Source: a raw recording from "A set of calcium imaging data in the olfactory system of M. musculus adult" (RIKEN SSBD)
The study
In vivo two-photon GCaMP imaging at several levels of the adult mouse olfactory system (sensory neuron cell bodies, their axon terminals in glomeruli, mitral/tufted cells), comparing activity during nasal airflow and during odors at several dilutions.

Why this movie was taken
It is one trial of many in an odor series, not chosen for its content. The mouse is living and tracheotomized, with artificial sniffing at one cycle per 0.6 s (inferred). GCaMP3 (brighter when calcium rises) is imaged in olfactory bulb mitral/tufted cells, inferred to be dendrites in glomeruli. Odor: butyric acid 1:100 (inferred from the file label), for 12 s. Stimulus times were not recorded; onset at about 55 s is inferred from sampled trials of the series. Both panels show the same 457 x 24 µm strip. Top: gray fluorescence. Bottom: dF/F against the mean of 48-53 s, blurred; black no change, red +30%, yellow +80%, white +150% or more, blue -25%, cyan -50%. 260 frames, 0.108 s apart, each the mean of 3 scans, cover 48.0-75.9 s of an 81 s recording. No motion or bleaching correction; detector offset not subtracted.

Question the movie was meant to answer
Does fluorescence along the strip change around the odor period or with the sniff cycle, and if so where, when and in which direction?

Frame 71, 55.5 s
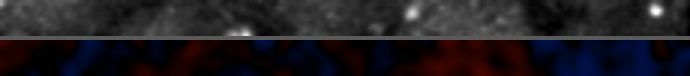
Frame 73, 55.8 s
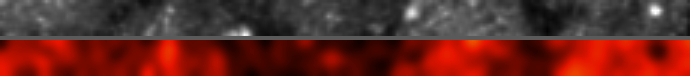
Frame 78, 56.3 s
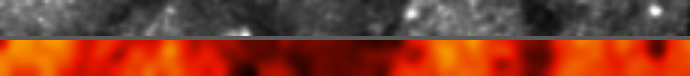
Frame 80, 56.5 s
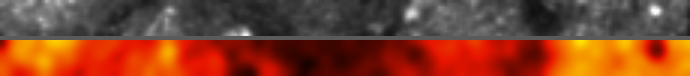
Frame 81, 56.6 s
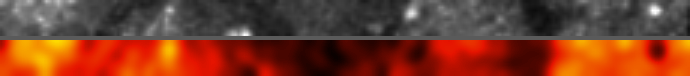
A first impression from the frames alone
First glomerulus to respond goes nearly silent in strong odor, then rebounds after odor end. Seen: this patch brightens first (about 55.5 s), reaches about 42% by 56.3 s, and swings only between about 3% and 16% by 62-67 s. It jumps from about 2% to 37% at 68.1-68.4 s, as the tufts beyond the gap fall to baseline, then pulses to about 50%. Inference: early on and late off suggests a high-affinity input that works on the rising and falling flanks of concentration and fails at the plateau. Sensory depolarization block, presynaptic inhibition and inhibition from the neighbouring glomerulus all remain possible. The movie does not separate them.

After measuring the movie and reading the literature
Smell patch quiets during odor, surges after it
In 4 of 4 trials of one smell at one strength in one imaged field, one patch of a mouse's olfactory bulb faded to a weak pulse while the strong smell lasted, then surged on every artificial sniff for nearly 8 seconds (to the end of the file) after it stopped, with the timing it had during the smell and not its timing in plain air; the cause is untested.

The cause is untested: no blank, flow or odor record, dilution series or sensory-axon movie was available. The pattern itself is firm, within narrow limits: one patch, one field, one odor, one dilution, 4 of 4 trials.

Seen. The patch between the second bright spot and the dark gap brightens at odor onset to 81-127%, then sinks within two to three seconds to a mean of 17-30%. It is not silent: it never falls to baseline and pulses with each sniff more strongly than in plain air. About one sniff after the neighbour beyond the gap loses its response, the patch surges, pulses to 95-124%, and is still raised when the file ends. The surge covers about x 390-540 and no other part of the strip. Motion, saturation and repeated frames do not explain it, and averaging three scans per frame would only blunt it.

Sniff timing narrows the cause. The patch leads its neighbour by 22-42 degrees in air, 89-95 during odor and 85-93 after odor, 4 of 4. The sniff clock is steady, and a simulated nonlinear indicator barely moves phase. So the surge resembles the odor response and not the airflow rhythm let loose. One caution: the air phase is pulled towards the neighbour in the nearest strip, probably by light spread; in the farthest strip the change is still 36-57 degrees.

Inferred. Odor lingering at lower concentration, on a glomerulus held down by the full dose, fits best (about 55%). Against it, the neighbour rests below baseline after odor, other patches keep little, and a lead of one frame in 3 of 4 trials is poor evidence for high affinity. A circuit OFF response that keeps odor phase remains a real rival (about 30%), and a flow event is possible. A second patch keeps only 1-2% of its 7-8% air rhythm after odor, which fits either lingering odor or lingering inhibition.

The nearest paper opened, PMC11908152, reports M/T glomeruli that weaken at high concentration and attributes this to inhibition. PMC8059884 places strong adaptation already in the glutamate input, and OFF-type M/T units are known. What is left as possibly new is the lasting post-odor surge at odor phase in one patch. The likely source paper could not be read, and these files carry its figure label, so the traces may be in print.

A blank valve trial, a concentration record in the nose and a dilution series on this field would decide: a weak dose should give a sustained large response at the same phase and no surge.

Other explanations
1) Circuit OFF response or release from inhibition with no odor left, about 30%. For: E falls one sniff before D rises in 4 of 4; E rests below baseline after odor; decrement-responsive M/T units exist (PMC6397952). Against: simple release should restore D's air phase, and it does not in 4 of 4. A lasting circuit change that also moves phase is not excluded.
2) Flow, pressure or second valve event at about 68 s, about 10%. For: neither flow nor valves are recorded. Against: sniff period is 0.599-0.604 s before and 0.600-0.602 s after by E, with E's phase moved by 27 deg or less, and the surge is confined to about x 390-540. A change of flow without a change of rhythm is not excluded.
3) A contaminant or different odor flushed on switching, about 4%. No file tests it.
4) Motion, focus, bleaching or display, under 1% for the surge (4 of 4 repeats). Slow drift may contribute to E's negative baseline.
5) Light spread from E, under 1% for the surge, because D rises as E falls; some spread in D's air rhythm is likely.

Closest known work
Nearest: PMC11908152 (opened, passages read). Same: M/T glomeruli, nearly half rise and then fall with concentration, the sensitive ones more strongly, explained by inhibition. Differs: separate concentrations measured in 1.2 s windows; no surge after odor in the passages read; its drop is said not to be rapid adaptation, while here there is an early peak and then a fall within 2-3 s.
Left as possibly new: one whole glomerulus-sized patch showing both a held-down plateau and a larger, lasting, sniff-locked response after odor that keeps odor phase.
PMC6397952 (opened, passages): M/T units responding to concentration decrements. Same: OFF-like M/T response. Differs: units, concentration steps, no patch-wide phase.
PMC3578271 (opened, passages): OFF responses in juxtaglomerular neurons. Differs: transient, other cells.
PMC8059884 (opened, read in part): stronger adaptation of glutamate input to M/T dendrites at high concentration, and M/T suppression matched by glutamate suppression. Differs: no surge in the passages read; it weakens the lateral-inhibition account.
PMC3929629 (opened, one passage): moth projection neurons shut off before odor end by inhibition. Differs: insect.
PMC7335155, PMC6056506, PMC5890244, PMC8578712 (opened, passages): no such surge in the passages returned.
PMC4585128, PMC5719977 (opened, no match for the words sought).

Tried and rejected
Motion, saturation and repeated frames: rejected as causes. Return of the plain-air rhythm: disfavoured by phase in 4 of 4. Change of sniff clock: per-window period and E phase show none large enough. Indicator nonlinearity: toy simulation moves phase by 2 deg or less; it is a model, not a measurement. Light spread: a gradient of D's air phase towards E was found in 4 of 4, so the air-to-odor change is given as a range and not as one number. My earlier wording that nothing else in the strip surges was too strong: the surge spans about x 390-540. My earlier wording that C's rhythm stays abolished was narrowed, because a 1-2% trace remains. Literature searches covered titles and abstracts only.

